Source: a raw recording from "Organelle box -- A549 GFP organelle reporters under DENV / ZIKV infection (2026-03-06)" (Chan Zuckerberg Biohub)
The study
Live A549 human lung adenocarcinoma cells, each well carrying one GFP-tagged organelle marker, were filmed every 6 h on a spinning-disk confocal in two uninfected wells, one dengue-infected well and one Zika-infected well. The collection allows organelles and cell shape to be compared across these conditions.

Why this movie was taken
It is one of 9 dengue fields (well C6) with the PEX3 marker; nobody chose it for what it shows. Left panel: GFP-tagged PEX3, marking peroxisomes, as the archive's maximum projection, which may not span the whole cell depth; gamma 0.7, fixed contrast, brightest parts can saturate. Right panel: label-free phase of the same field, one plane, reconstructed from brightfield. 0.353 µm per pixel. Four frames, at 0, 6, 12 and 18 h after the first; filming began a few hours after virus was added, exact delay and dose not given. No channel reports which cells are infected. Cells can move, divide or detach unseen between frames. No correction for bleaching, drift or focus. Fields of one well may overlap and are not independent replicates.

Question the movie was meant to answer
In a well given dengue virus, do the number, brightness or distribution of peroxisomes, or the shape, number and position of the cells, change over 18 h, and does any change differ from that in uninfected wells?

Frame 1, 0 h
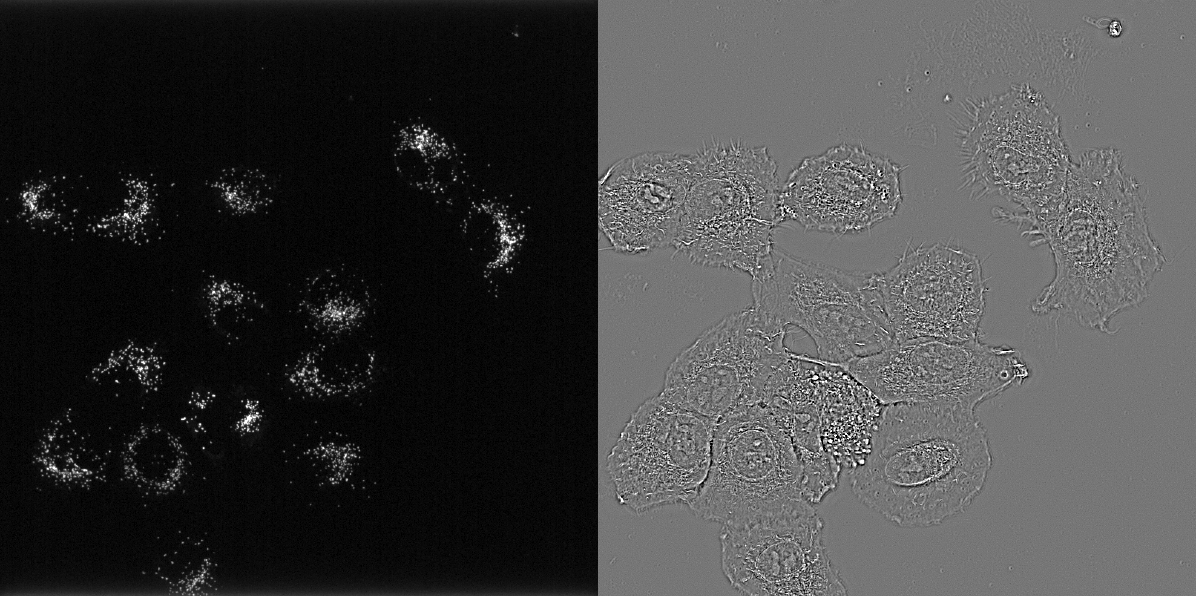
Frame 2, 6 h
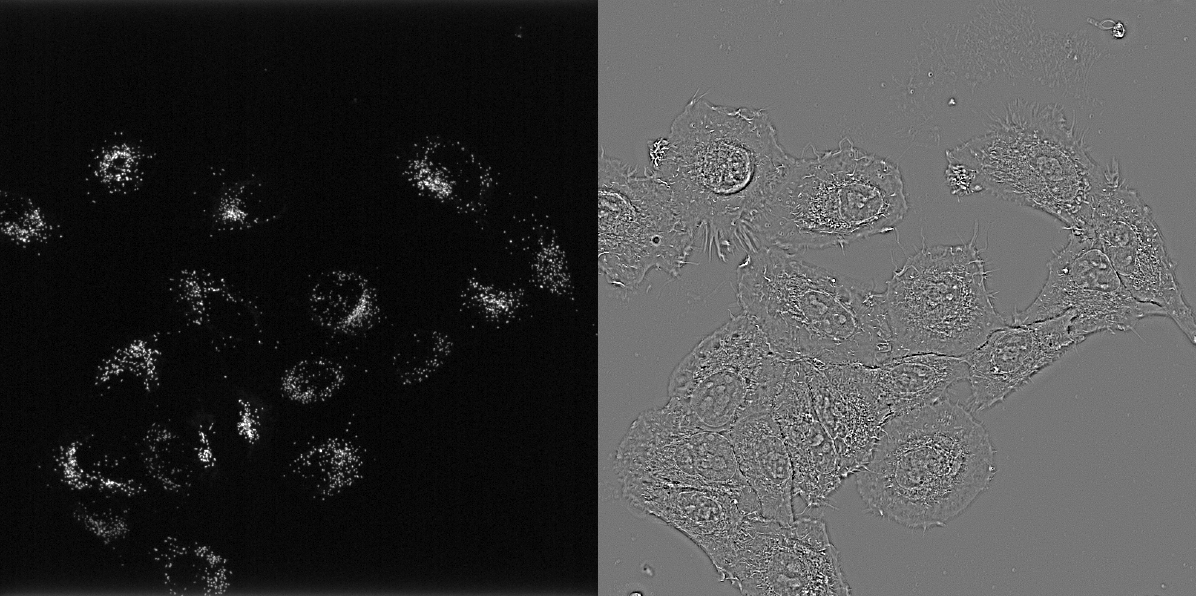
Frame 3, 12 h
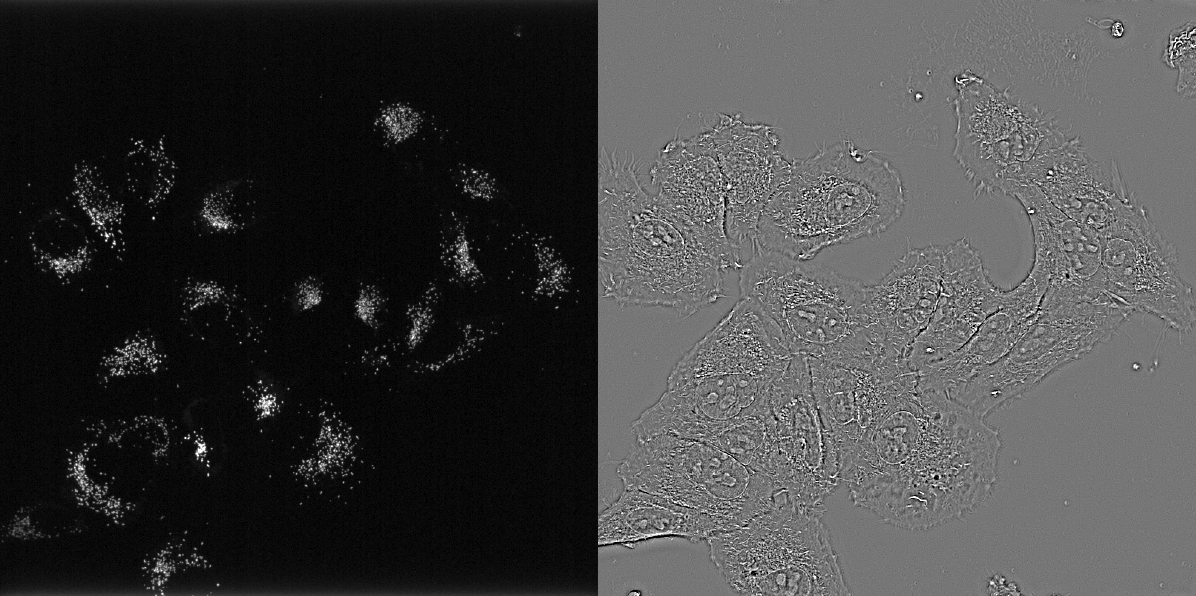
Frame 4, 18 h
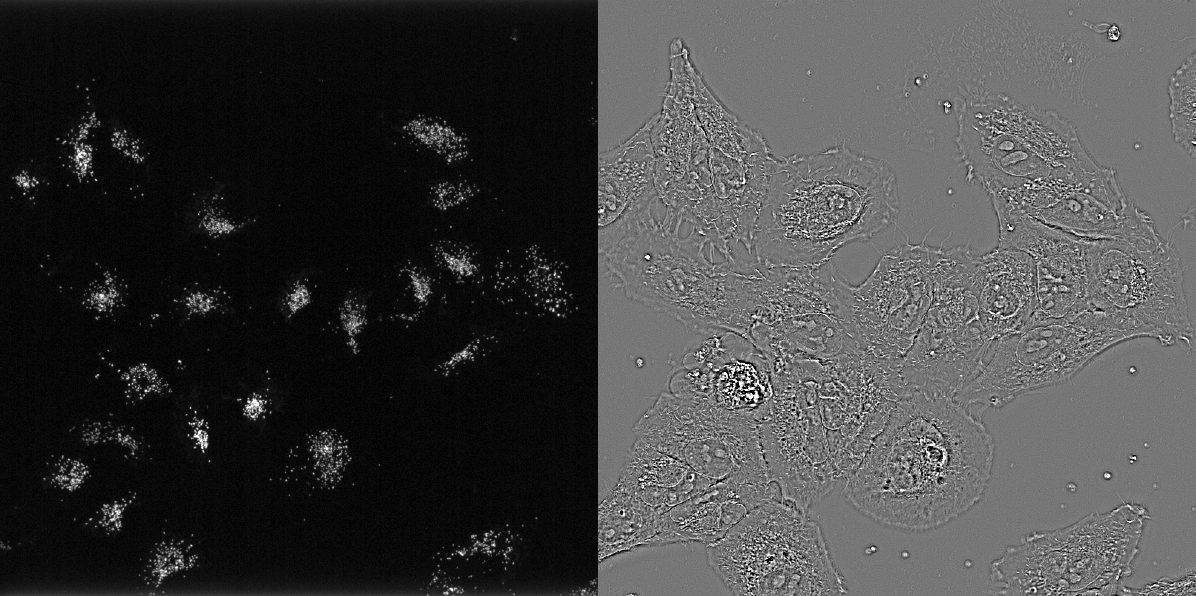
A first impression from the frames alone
Peroxisome sets draw inward, and end tighter than in uninfected fields. Seen: open crescents and rings at 0 h become mostly compact juxtanuclear clusters by 18 h. The earlier measurements give a typical distance from the set centre falling from about 7.5 to 5.5 µm, mostly after 12 h. Two dengue fields start like the uninfected ones and end tighter. Known: peroxisomes move on microtubules, and flaviviruses remodel perinuclear ER. Inference: dynein-biased gathering or viral rearrangement of the centrosomal region are possible. Smaller cells after division would also tighten sets, and the far-right cell at the free edge, which keeps a broad scatter, fits a role for available spread area.

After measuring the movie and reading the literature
Peroxisomes gather beside the nucleus in dengue well
In one dengue-treated well, peroxisomes drew closer together within 18 of 22 cells followed for 18 hours, against 2 of 7 followed uninfected cells, but infection was not marked, one of three dengue fields did not show it in followed cells, and uninfected fields as a whole also tightened somewhat.

Peroxisomes in these A549 cells begin as open crescents and rings around the nucleus. In this movie most become compact patches on one side of it by 18 h. Median distance from the set centre falls from 5.6 to 3.4 µm (ratio 0.61). The far-right edge cell loosens instead.

What this cannot show comes first. No channel marks infection, there is one dengue well, and motors, ER and cell height were not tested. The images are flat projections, so rounding could mimic gathering. Several comparisons also went against a special dengue effect. Uninfected fields tighten too, by 14% and 24%, and pooled unscaled spread at 18 h is equal, 4.12 and 4.15 µm. A population regression and automated linking over shorter windows found no difference. In field DENV_1 only two of five followed cells tightened.

What favours something beyond crowding is the behaviour of single cells and the scaling to space. Eighteen of 22 non-dividing cells in the dengue well tightened over 18 h, against two of seven uninfected cells (p=0.002). Excluding every cell whose outline had to be merged leaves 14 of 16 against two of six; excluding the strongest field, DENV_7, leaves seven of ten against two of seven. Signal per cell stayed about level, so peroxisomes were moved rather than lost. DENV_7 gained no sets and no density, so division cannot explain it there. Automated linking over 0-18 h agrees, and crops show rings closing into patches. The followed cells were not chosen blind.

The first reader said that an equal fall of area-scaled spread in uninfected wells would refute the idea. With each set's territory standing in for cell area, dengue and uninfected start equal (0.309, 0.296) and end apart (0.229, 0.275; p<0.001 with sets treated as independent). All three dengue fields fall significantly; neither uninfected field nor the Zika field does. This does not refute it, though a cruder field-average scaling separates DENV_1 less well.

My reading, an inference, is that crowding tightens sets everywhere and that many cells of well C6 add a within-cell gathering. Whether dengue is the cause remains open.

The record contains no analysis. The nearest paper opened, PMC8874546, concerns fewer peroxisomes with flavivirus capsid in A549; PMC10754076 shows ER, not peroxisomes, gathering near the nucleus. A change of peroxisome position in living cells was not found in a limited search. Antigen staining with true cell outlines in independent wells would decide.

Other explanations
1. Division and crowding alone. For: spread correlates with set signal (r=0.55); uninfected sets rise 27 to 40 and 20 to 34 and tighten; pooled unscaled spread is equal. Against: followed non-dividing cells, DENV_7 density, territory scaling. About 30% as the whole account.
2. Well or starting-state difference. Dengue sets began slightly looser unscaled (p=0.06), though not when scaled (p=0.38). One dengue well; with 3 fields against 2, no field-level test can be significant. Cannot be excluded.
3. Spread area and free edge. For: the far-right cell loosened, and an uninfected spreading edge cell went 4.6 to 9.8 µm, though its signal rose 234 to 407 so a neighbour may have been merged. Against: a dengue edge cell with free space tightened, 4.5 to 3.1 µm. Explains exceptions and perhaps part of the control difference.
4. Loss of peroxisomes. Followed cells keep their signal: median 18 h/0 h 0.94, 1.11, 0.97 in the three dengue fields. Counted puncta fell in DENV_7 (1347 to 931) but crowding lowers that count.
5. Projection or rounding. A flat projection of limited depth would make a cell that rounds up, or a cluster shifting over the nucleus, look tighter; spread was measured only in the plane. Contrast falls more in DENV_7 (2.98 to 2.56) than in uninfected fields (2.62 to 2.61, 2.68 to 2.63), which crowding or focus could give. Not excluded.
6. Viral ER condensation or dynein bias. Untested. The single dense Zika field shows no population fall; its few linked cells gave ratios 0.67-1.03 depending on setting (3-6 cells).

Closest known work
NEAREST: PMC8874546 (opened at passages). Same: peroxisomes, A549, dengue/Zika capsid; states that infected cells have fewer peroxisomes. Differs: number and capsid targeting in fixed cells, no gathering over time in the passages read. Left as new: a change of position in living cells of a dengue-given well with signal kept.
PMC6678468 (opened at passages): Zika reduces peroxisome number by 60-70% at 48 h in fetal astrocytes. Differs in virus, cell and measure.
PMC10754076 (opened at passages): flaviviruses gather ER into perinuclear compartments independently of microtubules; >80% of Zika-infected cells at 32 h. Same direction, but ER; no passage matched peroxisomes.
PMC10916854 (not opened, abstract only): dynein-tethered peroxisomes as a distribution readout; no virus.

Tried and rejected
Null or adverse: automated 6-18 h and 12-18 h comparisons; adjusted population regression; pooled unscaled 18 h spread; pooled peak-centred concentration at 18 h, 0.484 dengue against 0.470 uninfected, p=0.48; DENV_1 followed cells (2 of 5). Signal-adjusted spread at 18 h: DENV_0 -0.37 and DENV_7 -0.32, but DENV_1 (-0.15) is weaker than the controls (-0.22, -0.30). The earlier wording 'across the three dengue fields' is dropped for followed cells. Not run: nuclear size, true cell segmentation, infection staining, individual mitosis scoring. Several measures were tried without correction for multiple testing.

